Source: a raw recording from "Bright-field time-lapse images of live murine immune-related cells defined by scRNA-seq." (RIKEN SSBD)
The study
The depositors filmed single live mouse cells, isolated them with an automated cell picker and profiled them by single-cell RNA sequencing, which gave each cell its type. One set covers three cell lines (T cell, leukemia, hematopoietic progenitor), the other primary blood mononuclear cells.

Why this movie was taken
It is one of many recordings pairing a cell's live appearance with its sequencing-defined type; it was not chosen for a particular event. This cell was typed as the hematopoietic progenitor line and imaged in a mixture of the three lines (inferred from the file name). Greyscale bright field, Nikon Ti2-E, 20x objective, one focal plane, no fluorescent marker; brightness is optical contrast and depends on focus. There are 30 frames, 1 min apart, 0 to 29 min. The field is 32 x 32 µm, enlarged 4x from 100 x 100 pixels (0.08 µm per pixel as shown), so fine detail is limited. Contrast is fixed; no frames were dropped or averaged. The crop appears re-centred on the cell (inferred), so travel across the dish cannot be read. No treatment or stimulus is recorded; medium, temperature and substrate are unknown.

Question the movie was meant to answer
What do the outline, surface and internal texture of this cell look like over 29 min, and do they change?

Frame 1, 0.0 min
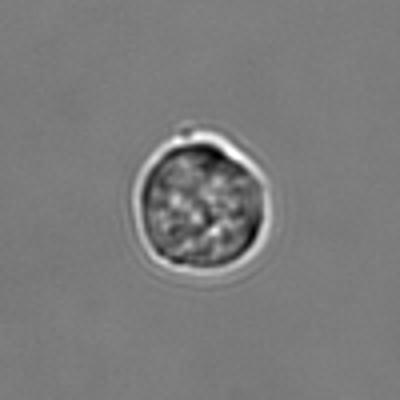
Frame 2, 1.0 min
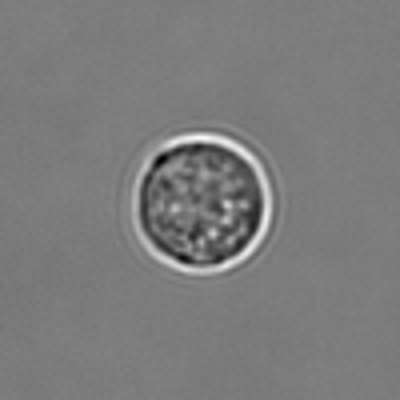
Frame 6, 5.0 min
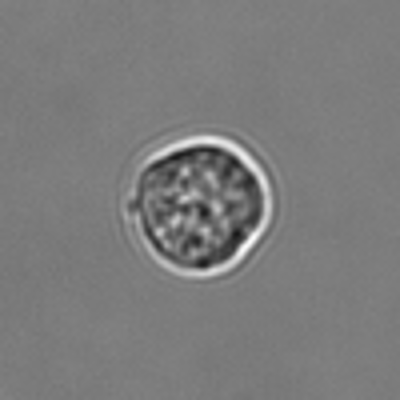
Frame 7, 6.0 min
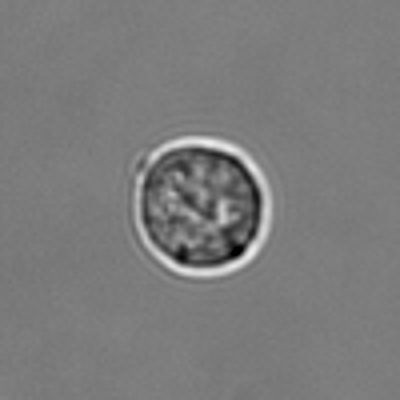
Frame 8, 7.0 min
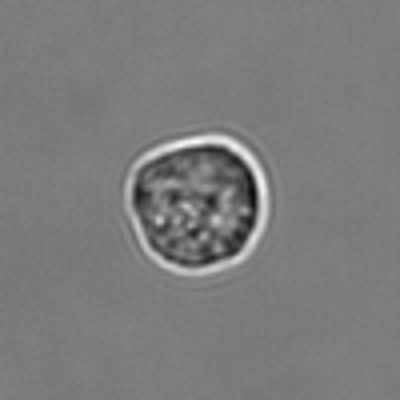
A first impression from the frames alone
The knob may mark a recurrently soft or contractile patch at a fixed place on the cell. In most frames where the knob is in profile, a dent, flat stretch, notch or faint double border lies on its clockwise side, by rough eye about 35-70 degrees away: 0 min (dented shoulder), 5 min (flat flank), 8 min (notch beside the bulge), 11-12 min (faint border), 24 min (dent), 26 min (flat flank) and 27 min (notch). The profiles at 0 and 24 min look strikingly alike. The notes treat the deformations as wandering over the surface. If the offset is real, part of the cortical weakness or contractility is fixed in the cell's own frame and turning moves it about. The constant handedness would also mean that the cell rocks and does not flip over. Exceptions are 23 min, when the bend lies much further from the knob, and 6, 13 and 25 min, when this stretch is round. Dents occur in many places, so chance is a serious alternative.

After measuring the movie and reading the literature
Cell outline flattens beside a tiny knob
In 1 round mouse blood-progenitor cell, the edge clockwise of a tiny surface knob was flatter than that frame's average in 10 of the 13 frames that show the knob, but a soft patch and a constant hand are not shown and the one other cell that could be measured did not repeat it.

The first reader suggested that a small knob on this round progenitor-line cell marks a soft or contractile patch, because dents seemed to lie 35-70 degrees clockwise of it. What cannot be tested comes first: bright field at one-minute spacing measures neither softness nor contractility, and no second progenitor cell had a trackable knob. The one other cell with a knob-like dot, a leukemia cell, showed no flattening (11 frames, p 0.28), though it is elongated and poorly outlined.

In the main movie I segmented all outlines and located the knob in 13 frames. The stretch clockwise of it is flatter than that frame's average in 10 of 13 frames. Its mean curvature is 0.79 of a circle's (p 0.008), and -0.58 when each frame is normalised (p<0.001). Searching all positions, the normalised minimum is at 57 degrees (p 0.001), but the raw search gives p 0.08 and raw whole-episode rotation p 0.25. The normalised minima of the two halves agree at 55 and 58 degrees, yet the first half is weak alone and its raw minimum lies at 138 degrees. Pasting real knob images onto knobless outlines does not create the effect, and no single frame carries it.

The stronger wording fails. True concavity falls in the window in 5 of 13 frames. Clockwise is flatter than counter-clockwise in 9 of 13, not significant (two-sided p 0.07 to 0.47), so neither a fixed hand nor a cell that never flips is established. The faint border at 11-12 min lies in a sector where the bright ring is dim even in knobless frames. The frames at 0 and 24 min resemble each other in image orientation more than in knob orientation.

Does the pattern turn with the cell? Across all 78 pairs, outlines aligned on the masked knob are slightly more alike than chance (r 0.062, p 0.0075). For consecutive frames the evidence is mixed: the three largest turns fit, but all eight pairs give p 0.056 and three are negative, and an unrestricted search recovers the knob's turn in only 2 of 8.

I therefore keep a narrow claim: in one cell, a flat stretch tends to lie beside the knob. A cell-fixed shape asymmetry is my inference; chance with selection is nearly as likely, because hypothesis and test share the same frames. The record does not report it. Asymmetric molecular platforms in round blood cells are known (PMC2794375); only a shape counterpart would be new. Many cells with a knob, a window fixed beforehand and a cortical reporter would decide it.

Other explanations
1. Chance and selection (about 40%). For: hypothesis and test share the same 13 autocorrelated frames; raw scan p 0.08; raw block p 0.25; weak first half; no repeat in the one other cell. Against: z scan p 0.001; leave-one-out stable; the five frames the reader called exceptions or did not list (7, 11, 14, 24, 26) still give -0.41, p 0.027.
2. Optical or segmentation effect of the knob (about 5%). Against: 39 pasted-knob controls changed curvature in the window by 0.000. Shading does contribute to the faint-border reading.
3. A soft or contractile patch fixed on one hand (about 10%). For: clockwise side stronger in 9 of 13. Against: handedness not significant; counter-clockwise flank also somewhat flat (z p 0.10, raw p 0.08), both pooled p<=0.0001, which also fits a raised cap with two flatter flanks. No mechanical readout.
4. Dents fixed in image orientation: not supported; consecutive lab-frame r averages 0.02 over 29 pairs, and -0.036 against 0.081 in the knob frame for the 67 pairs with a knob shift above 12 degrees.

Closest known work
Nearest opened: PMC2794375 (passages read). Flotillins are already asymmetric in unstimulated round T lymphoblasts and monocytes, and lie in the uropod of polarised CD34+ progenitors. Same: pre-existing asymmetry in rounded blood cells. Differs: molecular staining, no knob or outline curvature. Left as new: only a possible shape counterpart, in one cell.
PMC10778383 (passages read): blebbing is biased to edges poor in vimentin. Same: regional cell property sets where deformation occurs. Differs: fibrosarcoma cells and fibroblasts, blebs.
PMC5532237 (passages read): contour geometry predicts bleb sites in Dictyostelium. Differs: no landmark in the cell's frame.
PMC3619129 (passages read): ERM and flotillin caps in T-cell uropods; ERM is random in resting cells, which does not favour a pre-set pole of that kind.
Abstracts only: PMC4328143, PMC2808253, PMC7994562 (midbody remnants, a possible knob identity).

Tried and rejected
Knob distorting the fitted edge: rejected, 39 pasted-knob controls. Single-frame dominance: rejected. Lab-fixed dents: not supported. Three smoothing widths agree on the location. Arc-length curvature agrees, z -0.58. Jittering the knob angle by 8 degrees weakens z to a median of -0.47. Texture co-rotation at 1-min spacing: not supportive. Automatic outlines in the leukemia movie failed at first; a second outline allowed a weak test, negative. Could not be run: progenitor replicate with a knob, actin, myosin or ezrin reporter, mechanical probing, shorter frame interval.
Raw data handling: fixed contrast and no averaging or dropping of frames cannot create an angular offset; enlargement from 0.32 um pixels and the 1-min interval limit fine detail and tracking; re-centring does not alter angles from the knob. The excerpt is one cell and one focal plane, so selection of frames with the knob in profile remains a possible bias.

